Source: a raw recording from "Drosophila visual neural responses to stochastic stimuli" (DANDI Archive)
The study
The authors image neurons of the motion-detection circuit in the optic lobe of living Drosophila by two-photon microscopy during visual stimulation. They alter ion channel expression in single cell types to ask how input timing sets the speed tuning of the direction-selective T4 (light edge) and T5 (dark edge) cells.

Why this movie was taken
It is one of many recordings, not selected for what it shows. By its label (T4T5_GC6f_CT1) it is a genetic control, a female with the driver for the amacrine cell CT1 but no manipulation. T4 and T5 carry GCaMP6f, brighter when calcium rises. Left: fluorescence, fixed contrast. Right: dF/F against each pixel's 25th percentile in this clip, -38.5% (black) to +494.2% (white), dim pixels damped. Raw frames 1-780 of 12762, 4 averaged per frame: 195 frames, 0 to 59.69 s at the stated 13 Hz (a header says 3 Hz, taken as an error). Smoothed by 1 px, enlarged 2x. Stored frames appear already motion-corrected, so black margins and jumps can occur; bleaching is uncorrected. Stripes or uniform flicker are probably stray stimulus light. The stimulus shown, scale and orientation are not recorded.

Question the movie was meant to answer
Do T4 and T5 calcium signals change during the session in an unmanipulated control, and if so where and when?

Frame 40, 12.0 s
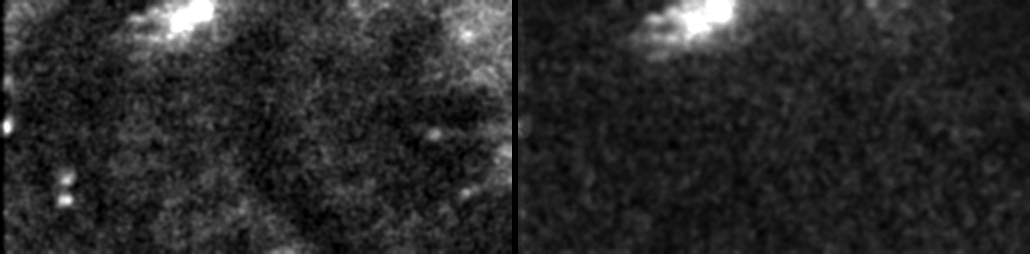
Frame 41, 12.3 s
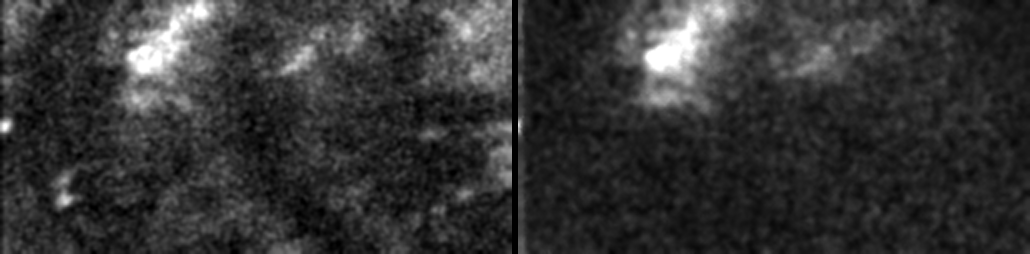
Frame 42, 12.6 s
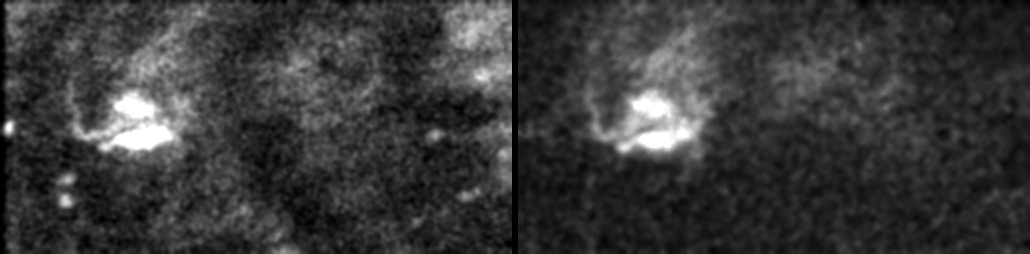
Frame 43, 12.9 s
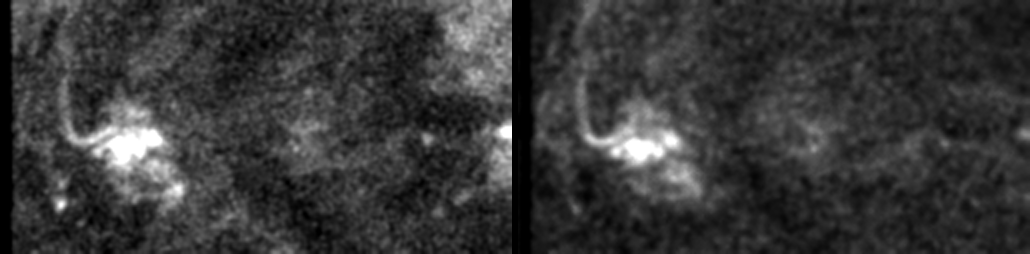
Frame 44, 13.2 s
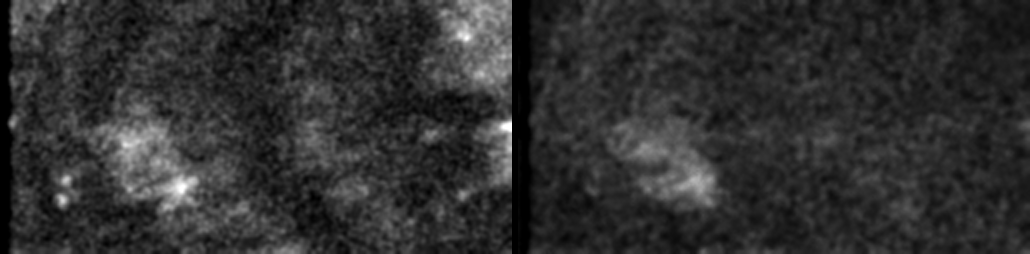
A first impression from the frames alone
The second area also seems to switch strips when the sweep reverses, giving an order of inward, outward, dark band, inward, outward. Seen in frames: in the first area, inward activity (12.6-12.9 s, 24.9 s) lies far from the dark band and outward activity (33.8-34.5 s) lies next to it. The earlier notes treat the second area as one follower. At comparable depth, however, its inward streak or patch (12.9 and 24.9 s) lies nearer the dark band, and its outward streak (34.2 s, and 33.2 s deeper still) lies farther from it. The four strips look roughly evenly spaced and are arranged by translation, not as mirror images across the band. Established knowledge: the four lobula plate layers hold terminals preferring front-to-back, back-to-front, up and down, in that order. Inference: an edge moving obliquely would drive one horizontal and one vertical layer, and its reversal would drive the other two. That predicts this alternating order, with a weaker response in the less aligned pair. The second area would then be another pair of layers, not a copy of the same map. Near the field edge the pattern is less clear: at 34.8 s the second-area response begins close to the dark band.

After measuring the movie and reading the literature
Only one brain area clearly switches strips
When the wave of activity reverses in this one fly, the brighter brain area switches between two side-by-side strips, but the fainter second area mostly reuses the same strip, so the proposed four-strip alternating order is not borne out.

First, what failed or could not be tested. The reader asked whether a later sweep would repeat the second area's far strip; it does not (0 of 7 blocks). Stimulus direction, scale and anatomy are not stored, so layer identity and cause are untested.

T4 and T5 terminals occupy four lobula plate layers, each preferring one cardinal direction. The reader proposed that in this control fly both areas beside a dark band switch strips when the sweep reverses, giving an alternating four-strip order from an oblique edge.

The quoted frames are described correctly. In the first area, inward sweeps lie about 50-65 px from the band and outward sweeps about 20-26 px. This holds in 4 of 4 sweeps around one reversal in one fly: 15 of 15 inward blocks and 13 of 15 outward blocks have the expected sign; the two exceptions are the deepest blocks of one sweep. It recurs in 1 of 5 other movies, an RNAi fly. Unaligned frames give the same counts, so alignment did not create it.

The second area is different. Its signal travels with the first area's (25 of 28 depth comparisons within half a frame), but profiles for opposite directions overlap (r 0.66-0.83). The far strip dominates in 1 of 2 outward sweeps, in at most 4 of 7 blocks with the original strips, and in none of the 7 blocks of the other.

Some measurements point the other way. That one sweep's centre lies 7-9 px farther out than both inward sweeps, with intervals excluding zero. At y 64-90 the far strip is brighter in both outward sweeps than in either inward one. By peak signal, 10 of 12 matched blocks shift outward, but only slightly (0.14 against about 1.4 in the first area), and by summed signal 6 of 12. A small graded bias remains possible; a clean switch is not seen.

I conclude that the first area is probably an opposed layer pair (about 85%), driven near its preferred axis. The second is perhaps the orthogonal pair (about 55%) or T5 dendrites in the lobula (about 30%), whose possible dark-edge bias rests on guessed polarity. Alternating oblique recruitment is about 10%.

The nearest opened paper, PMC5047565, already shows cardinal layer maps and recruitment of two regions by diagonal motion; PMC8769539 shows tuning by layer for edges. What is left as new is one streak in one sweep. The source paper could not be opened. Single-plane frames and four-frame averaging would not produce the first-area switch, but the excerpt holds only one reversal.

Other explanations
1. Oblique edge driving one horizontal and one vertical layer, reversal driving the other two (the reader's idea). For: far strip dominant in sweep C at y 64-103; small outward bias in 10 of 12 matched blocks by peak. Against: E, same direction, is near in 7 of 7 blocks; bias falls to 6 of 12 with summed signal. About 10%.

2. Second area is lobula layer 1, where T5 dendrites of all subtypes lie together. For: overlap; second/first peak ratio at y 64-90 is higher in the sweeps presumed dark-edge (B 0.64, E 0.93) than light-edge (A 0.22, C 0.22) (polarity guessed only from stray light). Against: it is about as wide as the two-strip first area, answers the presumed light sweeps too, and borders cell-body-like tissue. About 30%; not excluded.

3. Sparse sampling: the far streak is one or a few terminals in the plane. For: mainly one frame, one streak. Can hold with either anatomy.

4. Partial sub-layer preference in the second area, a graded shift. For: the A-C and B-C centre shifts exclude zero, and the peak index bias. Against: B-E and A-E centre shifts do not. Open, weak.

5. Motion, stray light or processing. Unaligned frames give the same first-area counts and no second-area switch in E (0 of 7). Unlikely.

6. Different stimulus at C and E; cannot be excluded, as the stimulus is not stored.

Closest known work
Nearest: PMC5047565 (opened). T4/T5 terminals form maps of four cardinal directions, and diagonal gratings recruit the two vector-related regions. Same: layered direction maps and the reader's premise. Differs: known directions, gratings; here no clean switch in the second area.

PMC8769539 (passages): GCaMP6f in T4/T5 terminals, ON/OFF edges in eight directions, four layers, broad diagonal tuning in layers A/B. Differs: single units, known directions.

PMC5582866 (passages): layer order and tuning. PMC5997761 (passages): T4/T5 dendrite and terminal layers.

Left as new: only the local far-strip bias in sweep C, one event in one fly. Not enough for a claim.

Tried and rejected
Alignment in a check failed on a library argument; landmark correlation replaced it. Its residual of 0 px (31 frames) uses the same landmarks at whole-pixel resolution, so it is not independent. Repeating on unaligned frames, with three strip choices and with peak or summed signal: the first area is unchanged in all; the second area is sensitive to the choice (C positive in 2 to 6 of 7 blocks, A in 0 to 3, E in 0 to 1). Moving the near and far strips closer to the band (8-32 and 36-60) gave the highest C counts (aligned 5 and 6 of 7) but also positives in A (3 of 8). Block bootstrap intervals treat neighbouring blocks as independent and are probably too narrow. Unsubtracted stray light saturated the first maps. In rec_15982267 the second-area signs are mixed and its reverse sweeps nearly silent.

Projection, averaging, excerpting: each frame is a single optical section, not a depth projection. Four raw frames (0.31 s) are averaged, which blurs along the sweep rather than across the band, and 1 px smoothing is small beside about 30 px strips; neither would make the first-area switch. Averaging could hide a brief far response in E. The clip is 780 of 12762 raw frames and holds one reversal, so repeats are unseen.

